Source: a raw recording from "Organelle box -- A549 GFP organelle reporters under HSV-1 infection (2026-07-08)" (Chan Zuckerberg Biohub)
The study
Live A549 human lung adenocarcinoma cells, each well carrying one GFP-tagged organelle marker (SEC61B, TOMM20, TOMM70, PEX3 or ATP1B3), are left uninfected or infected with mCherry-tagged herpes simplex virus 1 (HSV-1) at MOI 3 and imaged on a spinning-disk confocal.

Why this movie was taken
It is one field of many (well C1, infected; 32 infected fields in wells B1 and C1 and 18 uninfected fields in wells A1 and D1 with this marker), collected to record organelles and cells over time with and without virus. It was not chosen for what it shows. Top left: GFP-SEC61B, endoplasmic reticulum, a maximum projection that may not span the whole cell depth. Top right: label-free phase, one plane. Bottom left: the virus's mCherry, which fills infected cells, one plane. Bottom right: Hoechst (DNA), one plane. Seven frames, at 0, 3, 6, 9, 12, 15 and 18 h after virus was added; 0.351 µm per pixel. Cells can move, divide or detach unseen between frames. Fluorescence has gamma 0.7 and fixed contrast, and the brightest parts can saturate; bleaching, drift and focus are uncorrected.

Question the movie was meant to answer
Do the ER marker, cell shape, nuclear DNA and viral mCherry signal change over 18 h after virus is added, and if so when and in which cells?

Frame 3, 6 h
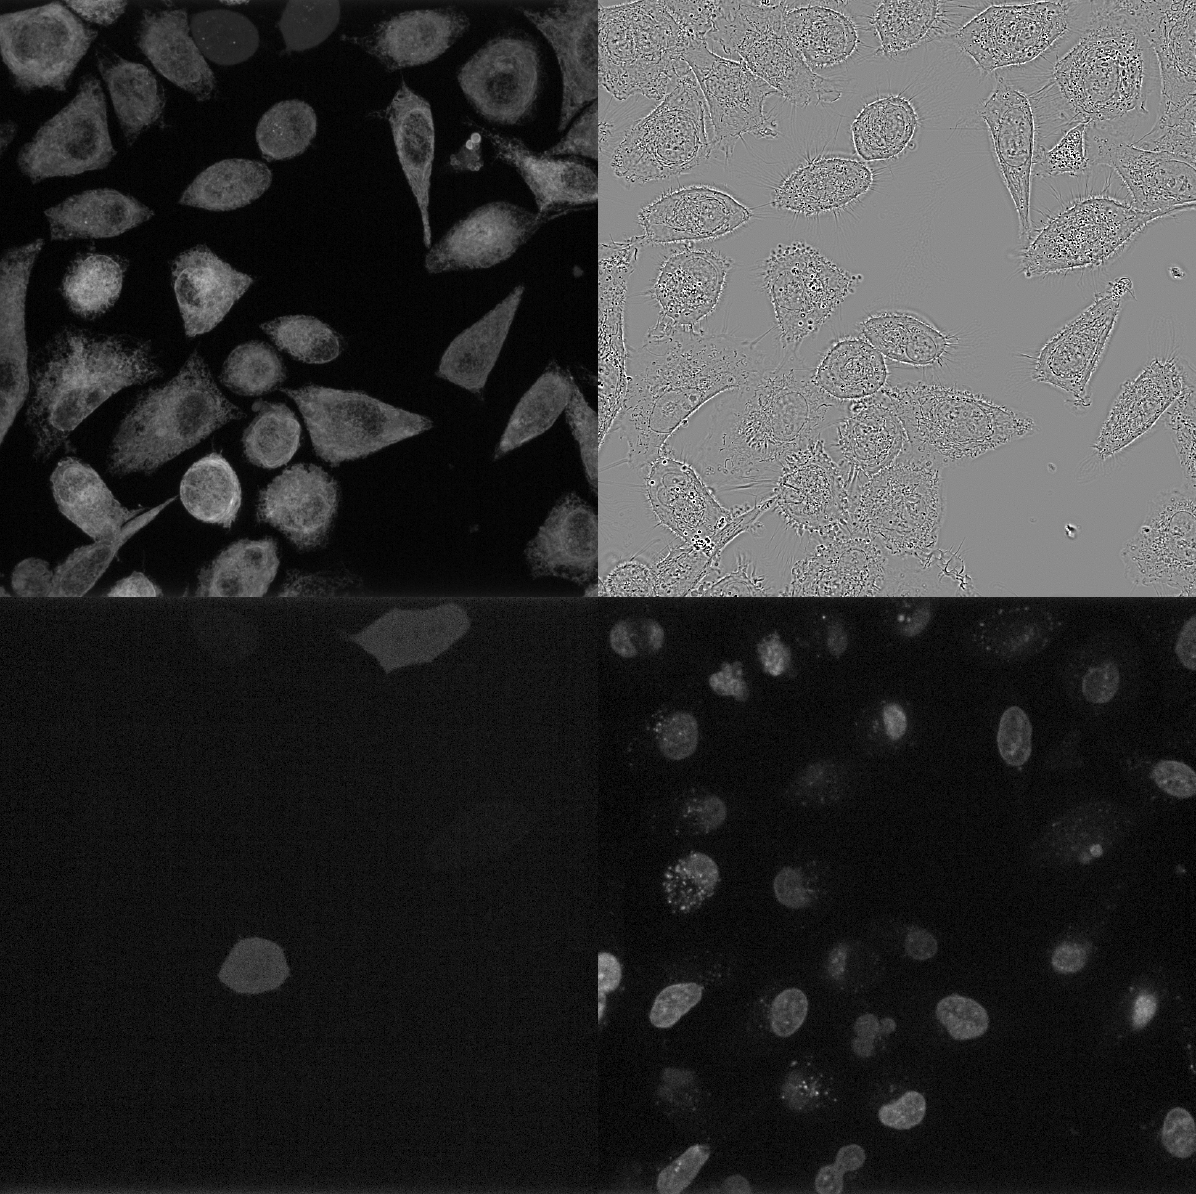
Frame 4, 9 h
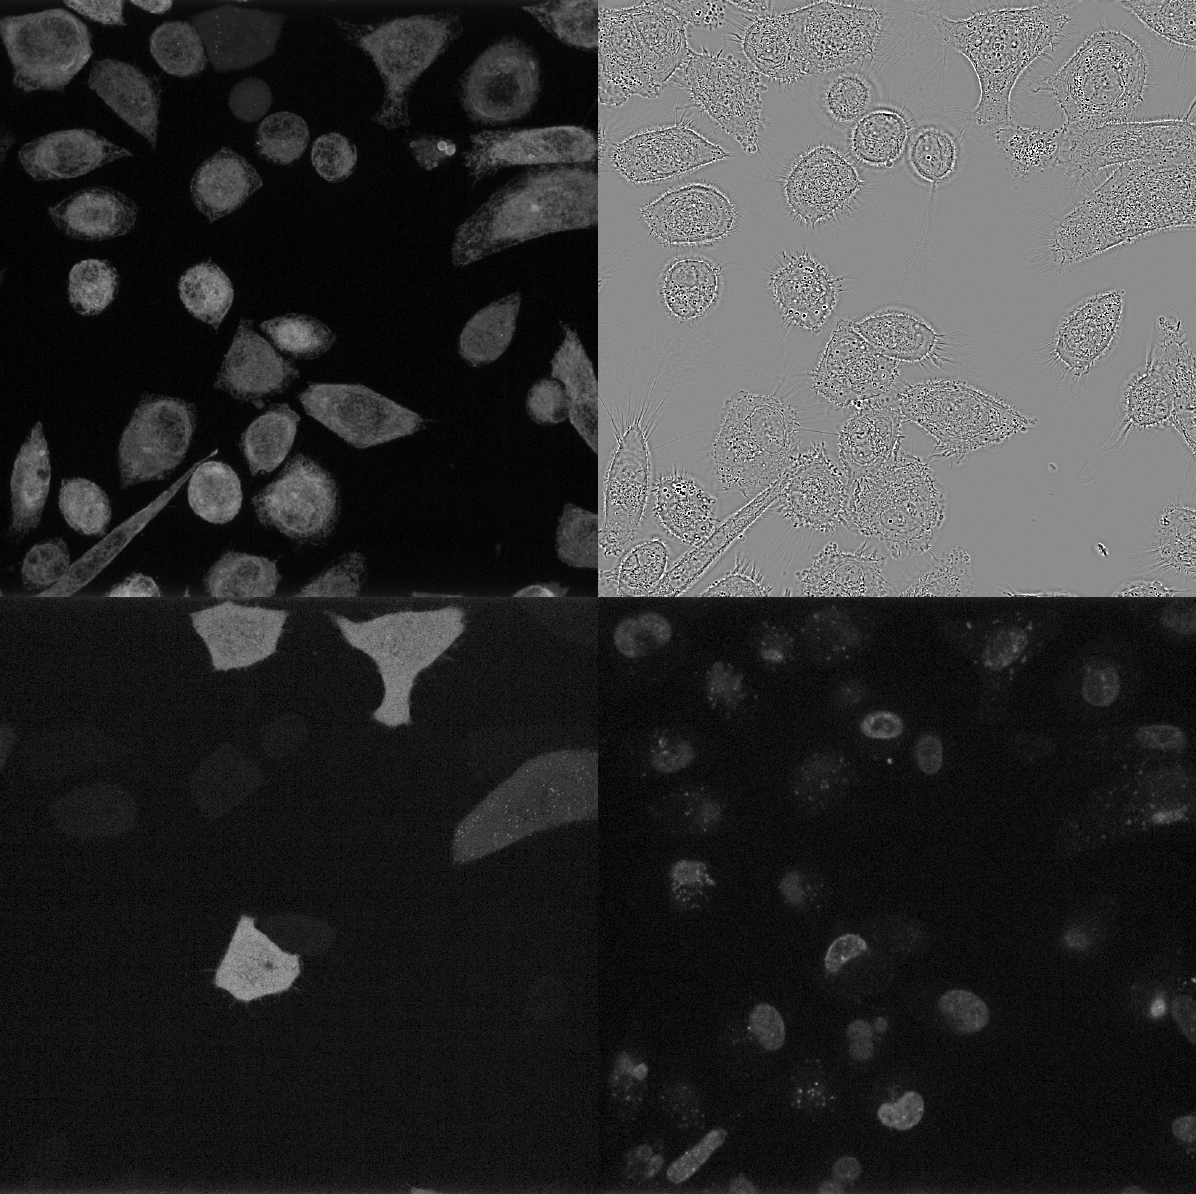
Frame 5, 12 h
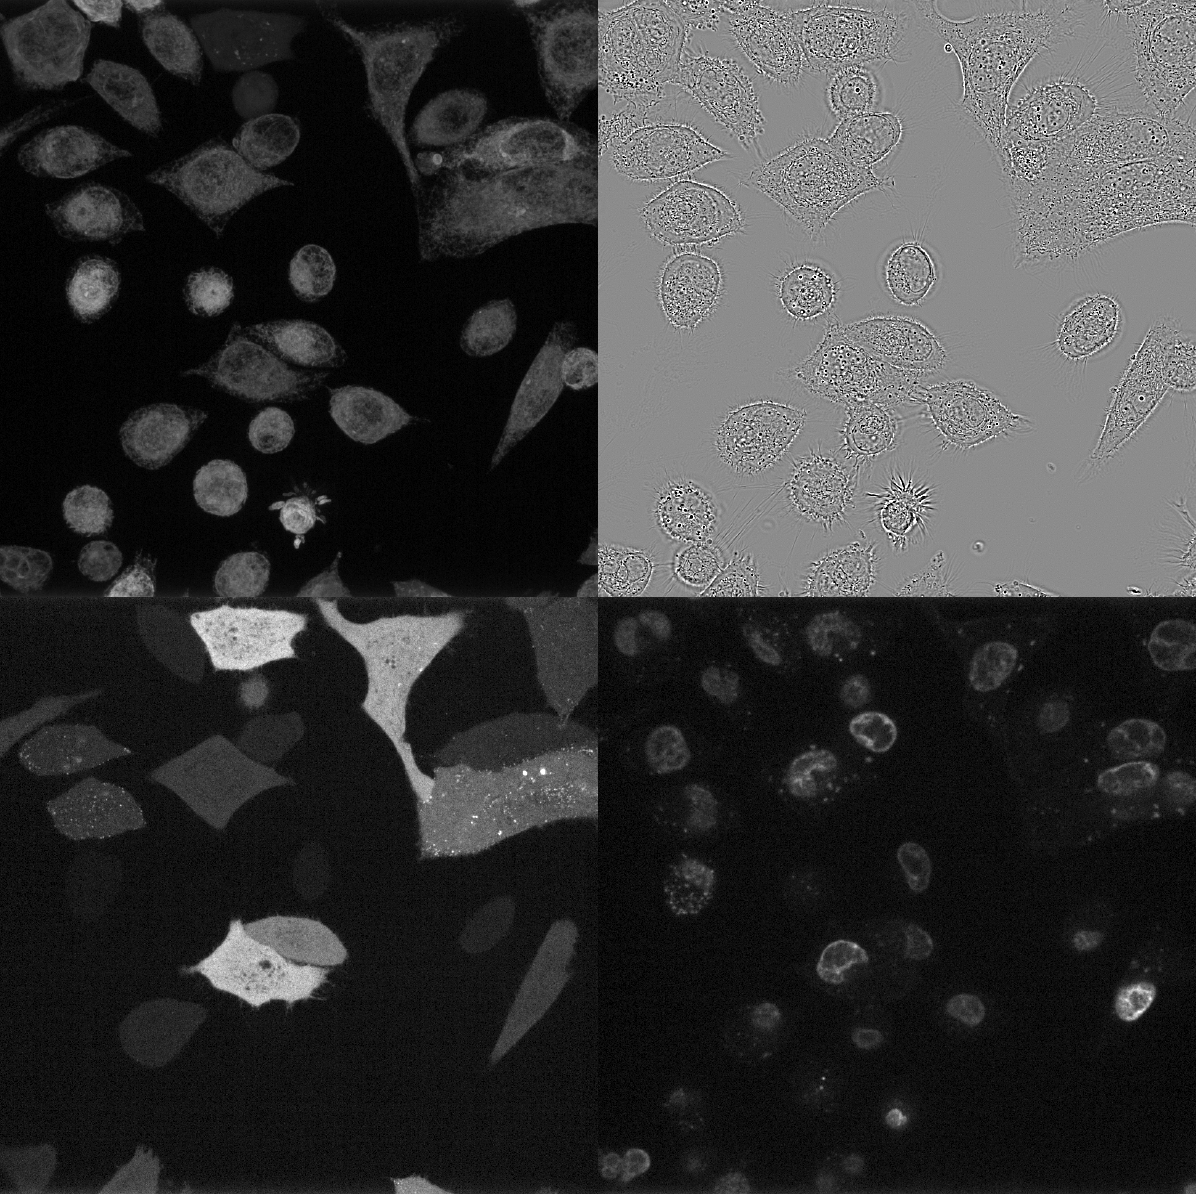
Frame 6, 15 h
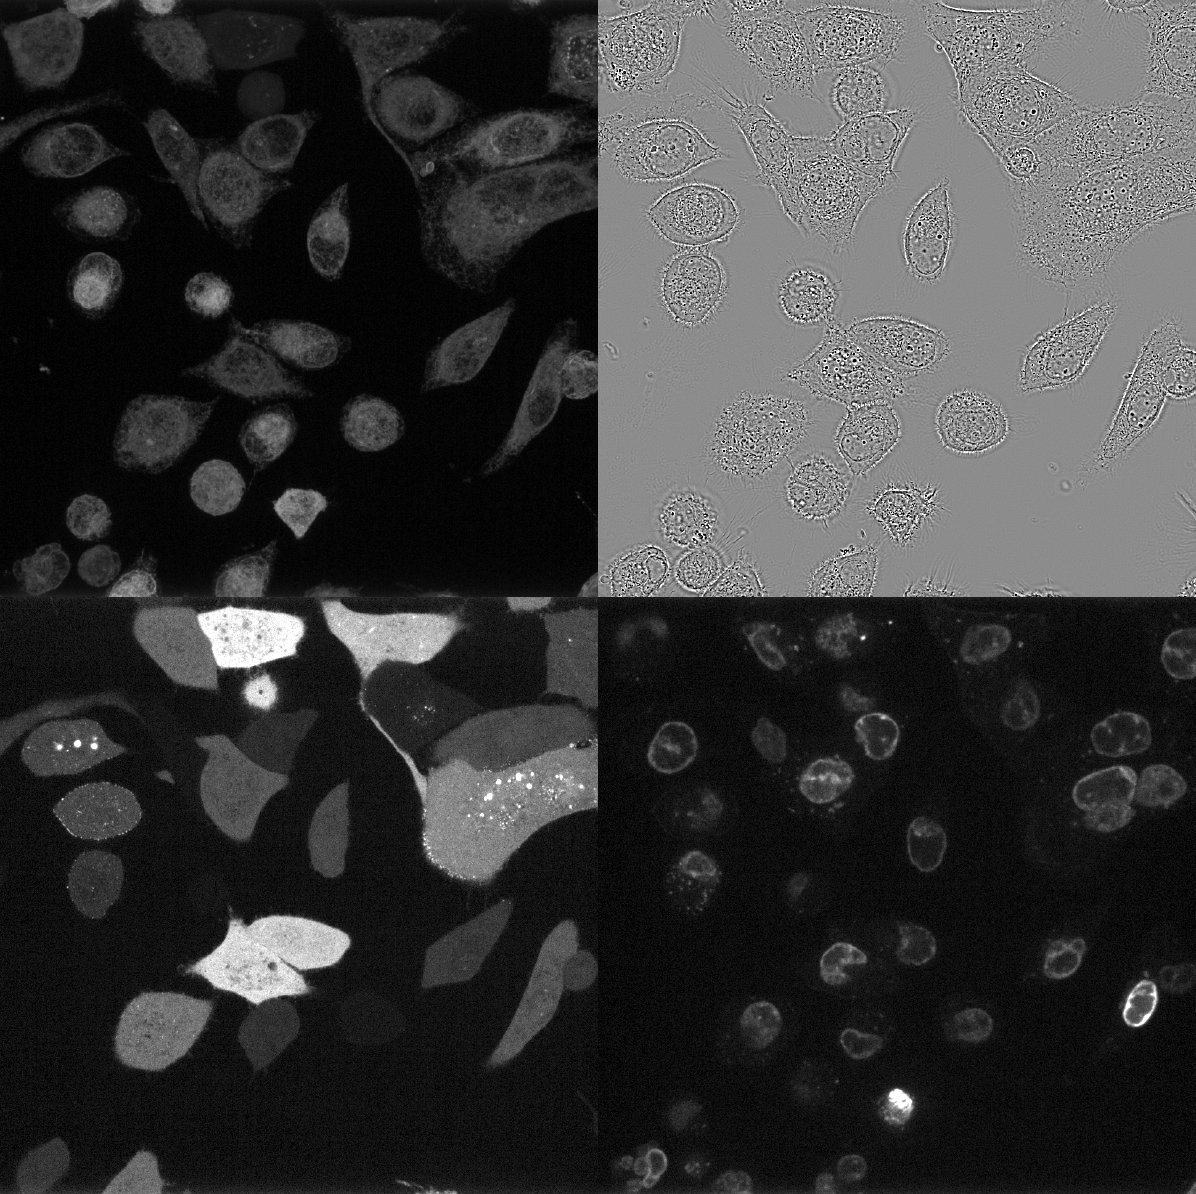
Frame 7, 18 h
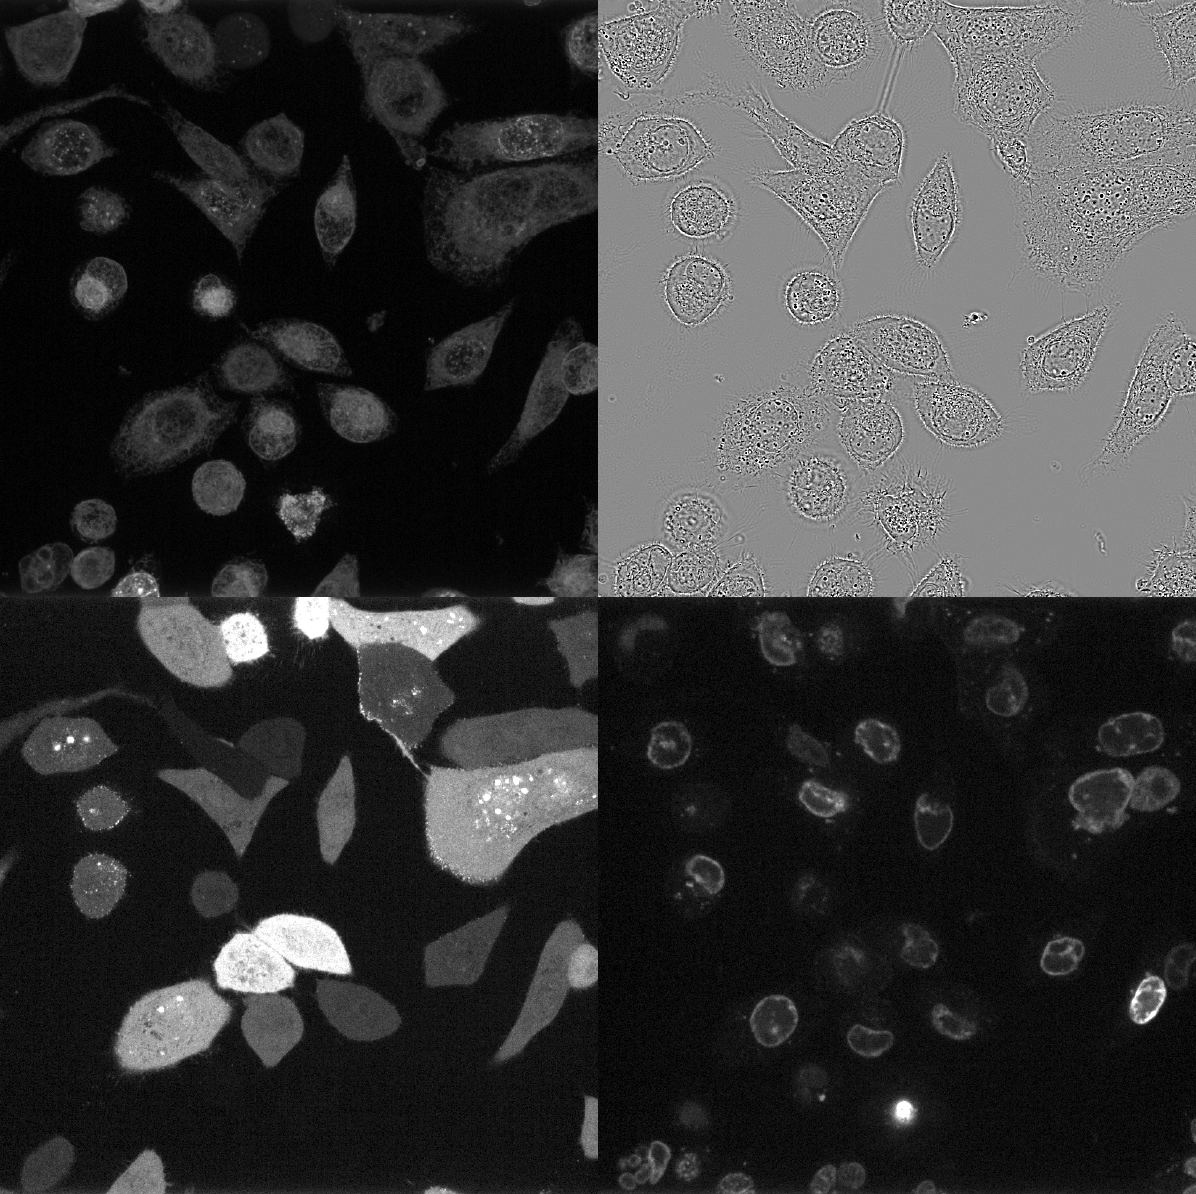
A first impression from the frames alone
Bright SEC61B spots appear over nuclei whose chromatin has moved to the rim. Seen: SEC61B was a smooth reticulum with perinuclear rims. From 15 h it gains discrete bright spots over rim-stained nuclei, more at 18 h, mostly without matching mCherry bodies. The notes record the same pattern in two other infected fields and not in uninfected ones. Known: SEC61B can reach the nuclear envelope, and HSV-1 remodels that envelope when capsids leave. Inference: the spots could be envelope folds, stacked or whorled ER, or SEC61B in nuclear invaginations. This is the only change in the ER marker that is not explained by cell shape. A maximum projection cannot tell envelope from overlying ER.

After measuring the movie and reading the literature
Late herpes infection speckles nuclei with ER membrane protein
Eighteen hours into herpes simplex infection, 21 of 80 sampled nuclei in infected wells showed many bright spots of a membrane protein that normally spreads through the endoplasmic reticulum, against 0 of 40 uninfected nuclei; whether the spots are folds of the nuclear envelope is untested.

Three needed tests could not be run: a 3D stack to place the spots in depth, lamin/UL34/capsid labels to link them to egress, and rounded or dying uninfected cells as matched controls. What follows is what the projections show.

HSV-1 capsids leave the nucleus by budding through the nuclear envelope, a membrane continuous with the ER. In the main movie the ER marker SEC61B looks smooth over nuclei at 12 h; one nucleus is clearly spotted at 15 h and at least five are at 18 h. All three other infected fields opened, from both wells, show it; two uninfected fields do not. In shuffled, unlabelled crops I scored 21/80 nuclei from infected wells as speckled at 18 h, 0/40 at 6 h, and 0/40 uninfected at 18 h. I was the only scorer and had seen the fields.

Automated counting was much less clear: 22/120 infected against 11/80 uninfected nuclei passed at 18 h, because overlapping ER mesh also gives peaks. Texture did differ (p = 2e-5). None of ten mCherry-low nuclei was positive, but the relation to mCherry level is weak (p = 0.052).

In the 21 speckled nuclei, spots are 7-10 per 1000 pixels inside the Hoechst outline and 0.9-2 just outside. These nuclei were picked for their spots, so this supports a nuclear location without proving it; a maximum projection could still lay ER over a nucleus. Rim spots lie on the Hoechst rim and some form strings. Bleed-through and saturation do not explain them. Nuclear-to-perinuclear GFP rose from 1.07 to 1.32 in 19 pairs. But across all infected nuclei that ratio is unrelated to texture (p = 0.60), so bulk movement from outer ER is not shown.

Marginated chromatin does not predict spots (rim index 0.78 in both groups), which corrects the first reading.

The best explanation is SEC61B gathering in remodelled nuclear envelope; tagged-protein aggregation, late damage or overlying ER remain possible. The nearest paper opened shows the ER protein VAPA becoming nuclear puncta in KSHV, read as nucleoplasmic reticulum. In HSV-1, ESCRT-III forms rim puncta that do not match calnexin, VAPB rises at the envelope, and large folds are mainly known when egress is impaired. What is left as new is SEC61B foci in HSV-1-infected cells, with live timing and frequency, in a limited search. No source paper exists. The archive's 3D stacks could settle the location.

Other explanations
1. ER above or below the nucleus (whorls, stacked ER). For: a maximum projection can put it over the nucleus, and this is not excluded without the stack. Against: spots are about 4-10 times sparser just outside the Hoechst outline (positives were selected on nuclear spots). About 0.15.

2. GFP-SEC61B aggregation at the envelope, or a general late-damage response. For: late onset; tagged marker; some spotted cells are shrunken. Against: many spotted cells are still spread or elongated, strings follow the rim, none in 40 control nuclei, though few of those were rounded or dying. About 0.2 as the whole explanation.

3. Optical artefact (bleed-through, saturation, noise, focus). Against: mCherry rank at spots 0.42, mCherry bodies do not match spots, 18/21 positives unsaturated, same display scale in controls. <0.03.

4. Unmasking as surrounding ER fades. For: field GFP falls, in infected more than uninfected from 15 to 18 h (C1_7 0.127 to 0.117; A1_4 0.147 to 0.146). Against: bright nuclear pixels rise 0.25 to 0.31 in pairs, though those nuclei were selected as spotted at 18 h. About 0.1.

5. SEC61B within nucleoplasm on chromatin. Hoechst rank at spots is neutral (median 0.47, range 0.34-0.78). Unlikely for a membrane protein.

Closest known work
Nearest: PMC12548478 (opened at passages). In KSHV-reactivated cells the ER protein VAPA goes from peripheral ER to bright puncta and tubules through the nucleus, read as nucleoplasmic reticulum with EM. Same: an ER membrane protein forms nuclear puncta late in herpesvirus infection. Differs: KSHV, 72-96 h, fixed cells, VAPA. Left as new: SEC61B, HSV-1, live timing and cell-to-cell frequency.

PMC6107581 (opened at passages): wild-type HSV-1 recruits CHMP4B-EGFP with UL31/UL34 to nuclear-rim puncta; CHMP4 or ALIX depletion causes inner-membrane invaginations. Differs: ESCRT protein; puncta did not associate with calnexin.

PMC6406291 (opened at passages): in HSV-1-infected HeLa cells VAPB rises at the nuclear envelope (NE:ER 1.18 to 1.80 by 16 h), with virions in nuclear invaginations by EM; calnexin NE:ER unchanged. No nuclear spots in the passages read.

PMC6681629 (opened): US3-deleted HSV-1 gives nuclear membrane folds and invaginations. PMC8706699 (opened): review of herniations and punctate egress-complex aggregates in mutants; wild type has few perinuclear virions. PMC8412291 (opened): HSV-2 egress complex deforms the envelope in transfected cells. PMC4181793 (opened): states that herpesviruses induce nucleoplasmic reticulum; studies a drug model.

PMC8673650 (abstract only): chromatin marginalisation and capsid access to the inner membrane.

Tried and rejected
First automated run gave no output. A permissive spot detector mostly found ER mesh. A stricter one still flagged 11/80 uninfected nuclei against 22/120 infected at 18 h, so it does not carry the claim; the visual scoring does. Texture against nuclear/perinuclear ratio: no correlation (p = 0.60). Rim index: no difference (p = 0.68). mCherry level: p = 0.052. Back-tracking by nearest nucleus across 3 h steps can swap cells. Not run: paired negatives, a second scorer, matched rounded controls, the other organelle lines. One literature search was refused at the limit, so coverage of ER markers in HSV-1 is incomplete.

